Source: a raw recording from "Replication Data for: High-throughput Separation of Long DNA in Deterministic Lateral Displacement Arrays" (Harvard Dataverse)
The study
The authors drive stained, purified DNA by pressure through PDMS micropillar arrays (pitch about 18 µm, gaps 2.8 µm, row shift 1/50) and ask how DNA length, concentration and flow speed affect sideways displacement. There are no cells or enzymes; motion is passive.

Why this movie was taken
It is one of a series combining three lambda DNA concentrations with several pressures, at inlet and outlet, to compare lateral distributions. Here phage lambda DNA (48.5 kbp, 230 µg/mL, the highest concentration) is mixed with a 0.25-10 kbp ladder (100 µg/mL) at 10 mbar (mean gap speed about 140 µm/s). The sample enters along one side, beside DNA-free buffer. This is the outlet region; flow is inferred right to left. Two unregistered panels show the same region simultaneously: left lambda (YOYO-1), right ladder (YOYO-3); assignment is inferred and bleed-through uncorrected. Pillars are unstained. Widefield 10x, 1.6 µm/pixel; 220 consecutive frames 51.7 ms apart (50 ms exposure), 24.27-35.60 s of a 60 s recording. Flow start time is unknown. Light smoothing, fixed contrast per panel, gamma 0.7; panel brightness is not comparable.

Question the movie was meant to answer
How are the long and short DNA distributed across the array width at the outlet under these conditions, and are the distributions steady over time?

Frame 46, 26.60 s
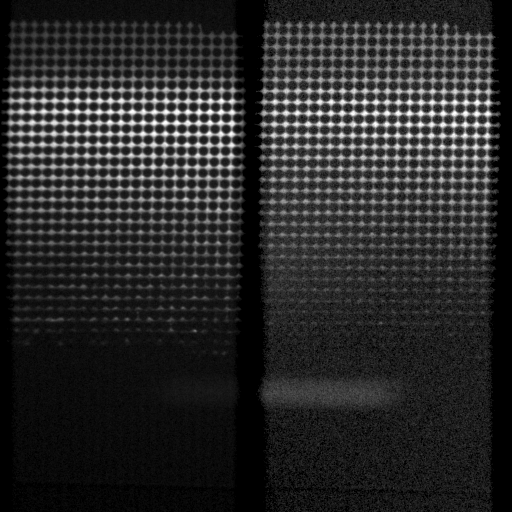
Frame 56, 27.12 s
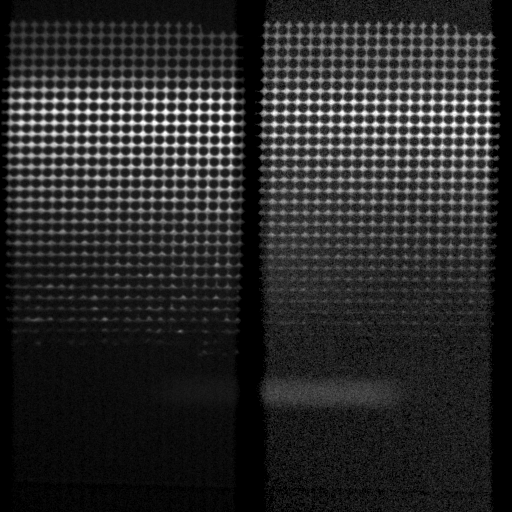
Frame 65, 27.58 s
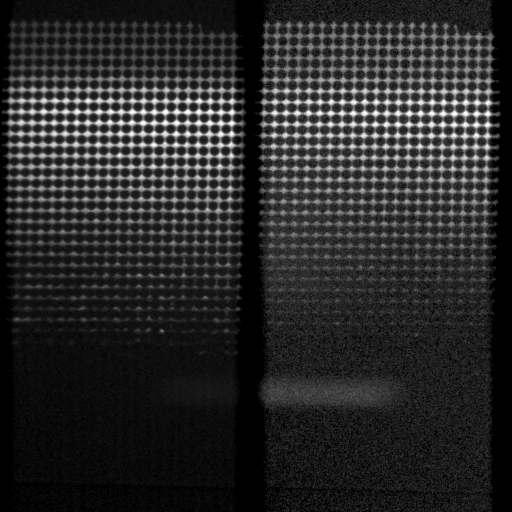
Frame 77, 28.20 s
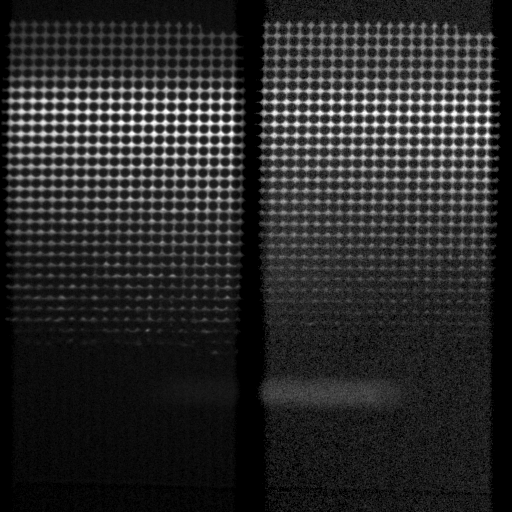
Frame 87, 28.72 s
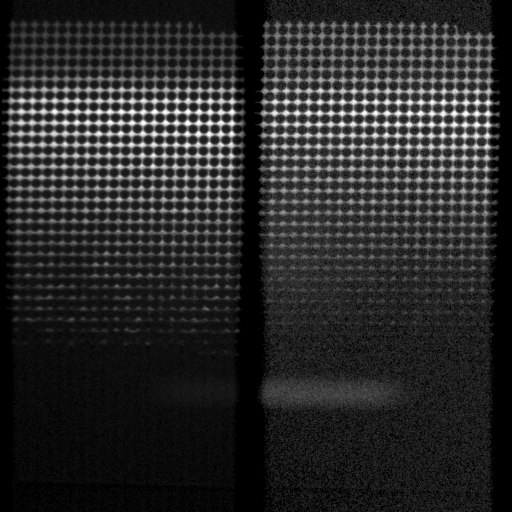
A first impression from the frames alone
Lambda repeatedly leaves its lane inward through one fixed gap, level with the place where the opposite array edge gains a lane. Seen: threads stand in the same connecting gap and then lie in the next lane inward, near 27.9, 30.8, 32.0, 32.3, 33.6 and 34.2 s. The farthest lane stays dark beyond. The step at the opposite array edge is at about the same distance along the flow. Inference: the number of lanes between edge and DNA margin is conserved, so these coils follow fluid running parallel to the wall. The rigid-sphere critical size would have relaxed lambda bump and hold its lane. The fixed site probably marks where the outermost DNA-bearing streamline crosses between lanes.

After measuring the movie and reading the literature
DNA lane ends where the array wall steps
The outermost row of DNA turns inward at one fixed gap because the pillar array itself ends there: its edge steps in by one lane, so everything in that lane has to move over.

What could not be tested comes first. There is no brightfield image, mask drawing, flow map or bead run here, so why the array edge steps is inferred. DNA turning at the step was seen in one movie only; in the other four the last lane is almost empty.

The turn itself is real. In the main movie the outermost lane of lambda DNA runs from the right to x about 195 px, bends round one pillar and joins the next lane inward. A spot detector finds DNA in the lane before the step in 218 of 220 frames and beyond it in 0 of 220. Signal passes in order from lane to gap (0.66 at 8 frames) to inner lane (0.75 at 3 frames), with no positive peak in the same lane further on. Inside the gap the outer half leads the inner half. The lane ends in each third of the movie, so averaging did not create it. A slightly raised mean beyond the step, 4.12 against 3.96, contains no detectable spot and is probably haze.

The interpretation fails because its premise is wrong. It takes the dark side for DNA-free buffer moving through more pillars. Pillar outlines in all five movies show the array ending there, with a one-lane inward step at x about 195-213 px. Pillar spacing disappears from the signal just past that edge in 5 of 5 movies. The step is present from 10 to 3000 mbar and in dilute runs with almost no DNA at that edge. The array measures about 520 um across, the stated 0.5 mm. There is no further lane for a bumping coil to hold, so the turn says nothing about softness or critical size.

The likely reason is ordinary chip design: rows tilted 1 in 50 in a straight channel must gain a lane at one wall and lose one at the other. The opposite edge does gain a lane nearby. The 50-pillar repeat lies outside a view of about 20 pillars.

Against a tidy account: automatic step fitting failed, so positions are by eye; interior gaps also hold threads, in up to 144 of 220 frames, and their direction could not be resolved in 7 gaps tested.

The paper gives tilt, period and width but, in what I read, not the step. The nearest paper opened, PMC11506467, treats altered flow at DLD boundaries. Little is left as new: whether such steps broaden a wall-hugging band, unmeasured here.

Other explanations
1) Streamline crossing lanes in open array beside buffer (first reader). For: fixed site, inward passage. Against: no pillars beyond the margin; step present in 5 of 5 movies over 10-3000 mbar and two lambda concentrations. About 0.01.
2) Local blocked or malformed pillar. For: fixed site; the movies may share a chip, so repetition alone does not exclude a mould defect. Against: pillars round the step look regular and the opposite edge steps by one lane at a similar distance. About 0.01.
3) Lambda failing to bump because it is soft or stretched. Against: there is no onward lane to hold. Bumping elsewhere was not tested. About 0.01 for this site.
4) Imaging or averaging artefact. Against: per-frame detection and ordered lagged passage. Below 0.01.

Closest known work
PMC11506467 (opened, passages only) is the nearest: flow and critical size deviate at DLD array boundaries, and boundary shape is redesigned. Same: edge behaviour in a DLD array. Differs: cells, no DNA, no lane tracking. Nothing of consequence is left as new here.
PMC9611613 (opened): same device and data; turn not discussed in what I read.
PMC10893274, PMC10603618 (abstracts only): DNA waves in pillar arrays; different phenomenon.
PMC5827740 (abstract only): viscoelastic shift of DLD critical size; does not bear on an array edge.

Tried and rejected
Automatic step fitting failed in most panels: it returned inconsistent positions and signs, so step positions are by eye from checks.
Direction in interior gaps: 7 gaps tested; half-gap correlations were weak (at most 0.26) with no consistent sign, so no inward or outward claim is made there.
Interior gap counts depend on a pillar-centre background, and haze varies by row; they show only that threads are not unique to the step.
Intensity balance: outer two lanes about 305-370 upstream, 216-265 just downstream; third lane about 430 to 477-500. Fits inward transfer, but illumination falls off and some of the rise comes before the next lanes, so not used as proof.
Main-movie top and bottom steps differ by a few pixels (about 200 and 195); in other movies the offset was not measured reliably.
Vertical stripes at about pillar spacing continue past the array in several panels. They have no lateral pillar periodicity and were taken as an imaging or encoding pattern, cause unknown.
Averaging or excerpting: the lane ends in each third of the movie and in single frames. The brightened display and dark pillars are what hid the array edge from the first reader. Flow start and the rest of the 60 s were not seen.

